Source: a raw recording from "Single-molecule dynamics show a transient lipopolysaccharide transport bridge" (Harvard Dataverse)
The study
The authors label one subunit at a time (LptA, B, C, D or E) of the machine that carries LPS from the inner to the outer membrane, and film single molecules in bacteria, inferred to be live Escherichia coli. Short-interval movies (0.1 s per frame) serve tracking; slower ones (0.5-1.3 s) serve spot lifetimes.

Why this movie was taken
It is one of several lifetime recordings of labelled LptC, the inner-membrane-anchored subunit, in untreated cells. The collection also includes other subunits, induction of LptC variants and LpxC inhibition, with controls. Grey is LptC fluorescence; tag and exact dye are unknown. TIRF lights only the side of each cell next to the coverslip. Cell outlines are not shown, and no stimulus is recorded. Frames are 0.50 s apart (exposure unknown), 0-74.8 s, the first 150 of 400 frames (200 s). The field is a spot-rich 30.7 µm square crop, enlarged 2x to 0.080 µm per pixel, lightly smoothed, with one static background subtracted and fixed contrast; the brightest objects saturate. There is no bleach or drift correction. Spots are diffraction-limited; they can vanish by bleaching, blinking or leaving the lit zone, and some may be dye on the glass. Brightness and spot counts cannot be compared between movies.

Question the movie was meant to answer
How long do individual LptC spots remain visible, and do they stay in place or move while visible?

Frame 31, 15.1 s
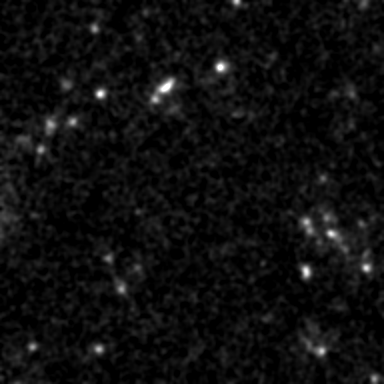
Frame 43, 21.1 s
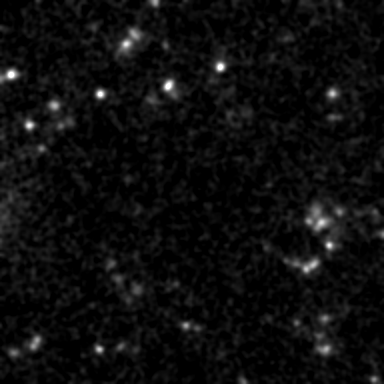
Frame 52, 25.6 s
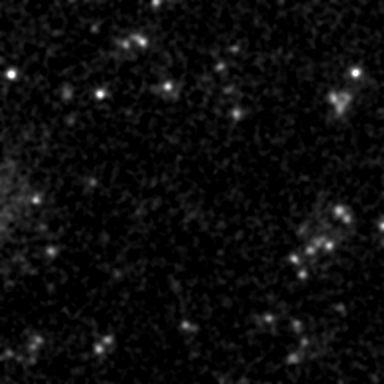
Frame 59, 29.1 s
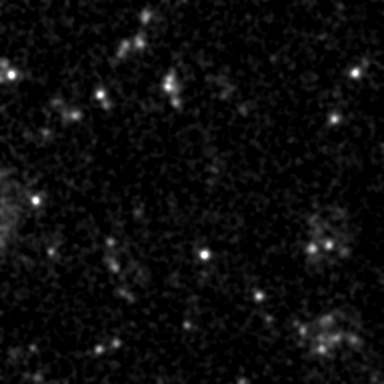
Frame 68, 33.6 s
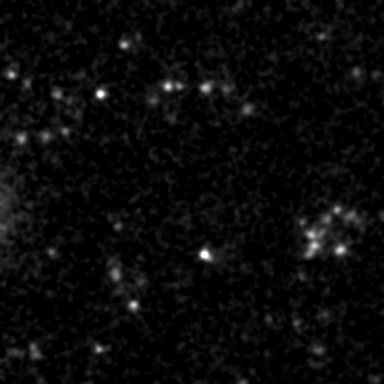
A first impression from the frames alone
Bright fixed puncta often fall to a long-lasting dim level at the same site. Seen: at least four fixed puncta share this pattern. The one above mid-field is bright until about 22 s, then dim at the same place at 25.6-27.6 s. The upper-right one is bright at 25.6-29.6 s, then dim at its site to about 40 s. The two mid-field puncta drop by 49.7 and 52.7 s, and faint remnants remain at both sites for about 20 s. Established: a lone dye normally bleaches to background in one step, although dim photoproducts and several dyes per punctum both exist. Inference: either many bright puncta hold several emitters, or the dye has a stable dim state. A brightness threshold would then end a lifetime while the object is still there. The return near one site read in the notes as possible recapture (22.6-25.6 s) may be this dim state plus a passing neighbour.

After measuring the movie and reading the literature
Some glowing molecules dim to one third, staying put
In one film of single labelled LptC proteins, 4 of 24 well-isolated bright spots dropped within about one frame to roughly a third of their brightness and stayed visible at the same place for at least 11 seconds, which may be a dimmer state of the dye, although a second, dimmer dye has not been ruled out.

The movie was made to time how long single labelled LptC molecules stay visible. A bright fixed spot is expected to vanish in one step. The first reader saw several that instead fell to a dim level and stayed.

What is seen. All four named sites do this. Each is empty, becomes bright within about a frame, then drops within about a frame to a lower level; a fifth site, (242,96), behaves the same. In all, 5 of 24 isolated bright endings left a fixed remnant, or 4 of 24 without the site crossed by a neighbour; 19 of 24 went straight to background, so 'often' is too strong. Displaced control positions gave 0 of 563.

The four clean sites have dim-to-bright ratios of 0.31, 0.32, 0.32 and 0.33. The bright level is clipped by the display and had to be fitted from the unclipped part. A deliberate clipping test showed a bias of a few per cent, so the ratio may be nearer 0.30. Clipping, smoothing and cropping change the number but cannot create a remnant where the earlier level was zero.

What went against it. I repeated the count with time reversed. A dim level followed bright at 5 of 24 and preceded it at 2 of 24 (p=0.21), and no other movie showed a significant excess. Other ratios in this movie are 0.37-0.44, look-alikes in a second LptC movie range over 0.27-0.56, and one clean site has an unexplained 35 nm shift. So the four sites are individually convincing, while a general bright-then-dim rule is not shown.

What is inferred. The equal ratio and the lack of a two-thirds level speak against three equal dyes bleaching in turn. A dim state of one dye is the simplest reading, about 0.55. Similar upward steps, and a site alternating between two levels at 0.36, would fit a reversible state. Two dyes of unequal brightness remain possible, about 0.3. The cause is untested: that needs the labelled protein on glass, unclipped intensities and two-colour imaging.

The effect on lifetimes is also untested. The dim level, 82-99 against noise of 6-8, would pass an ordinary threshold; only a high one would cut the track.

The source paper could not be read. The nearest paper opened, PMC11543600, already describes dimmer dye photoproducts and warns single-molecule users. What is left as new is small: a roughly one-third level at four spots in one movie. It is a caution about the label, not a finding about LPS transport.

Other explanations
1. Two or more emitters, equal or unequal (about 0.3). For: 0.44 at 'above' and (11,74), and 0.42-0.56 at several other2 sites, suit two similar dyes; the non-significant time order does not favour a one-way dye change. Against: 0.31-0.33 at the clean sites, no two-thirds level, all emission arriving at once. An unequal pair is not excluded.
2. A different molecule at the same site by chance (about 0.05 for the four clean sites). For: 'above' is crossed by a neighbour, and dim-before-bright occurs at 2 of 24. Against: 0 of 563 displaced controls, no spot before arrival, remnants of 23-51 frames. Displaced controls do not test repeat binding at one site.
3. Clipping, smoothing, background subtraction, cropping or drift (about 0.02). Clipping hides the bright level and biases the ratio by a few per cent but cannot make a remnant; pre-arrival levels are about zero.
4. A step in depth of the lit zone or dipole turning (about 0.06). Could dim one dye; the equal ratio at four places speaks against it.
5. A biological state of LptC (about 0.02). Nothing links the change to the protein.

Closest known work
Nearest opened: PMC11543600 (passages): organic dyes photoconvert to blue-shifted, less bright products; warns that isolated single-molecule tracking and localisation need care. Same: a dye becomes dimmer instead of dark. Differs: measured mainly by confocal/STED and FCS, other dyes, no single-site one-third level. Left as new: only the roughly one-third level at 4 of 24 isolated spots in this movie.
PMC8154212 (opened, passages): rhodamines such as TMR lose alkyl groups under light, shifting colour and brightness. Same: a fluorescent product. Differs: mainly ensemble chemistry in the passages read.
PMC11301680 (opened, passages): HaloTag dyes in live E. coli; blinking and missed localisations split tracks. Differs: on/off switching, no intermediate level.
PMC3587577 (abstract opening only): reversible bright-to-dim state of a probe binding a metal ion. Differs: a metal-quenched sensor.
PMC10821931 (abstract opening only): blinking differs among rhodamines and other dyes.

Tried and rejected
- Core-mean intensities for ratios: rejected because bright spots clip; replaced by clipped-pixel-aware fits, checked by artificial clipping and simulation.
- All-site census: dim levels precede bright ones almost as often as they follow (main 6 after, 3 before; other2 20 and 15; LptA 3 and 4).
- The same test on isolated sites only: main 5/24 after, 2/24 before; other2 8/44 and 5/45; LptA 1/19 and 2/15. No movie significant. This went against my first, stronger wording.
- Equal-copy-number explanation for the clean sites: disfavoured, not excluded for unequal pairs.
- 'Above' ratio excluded from the mean because a neighbour crosses at 46-51; its later value, 0.44, does not fit one third.
- Ten literature searches: no report of this in Lpt data.

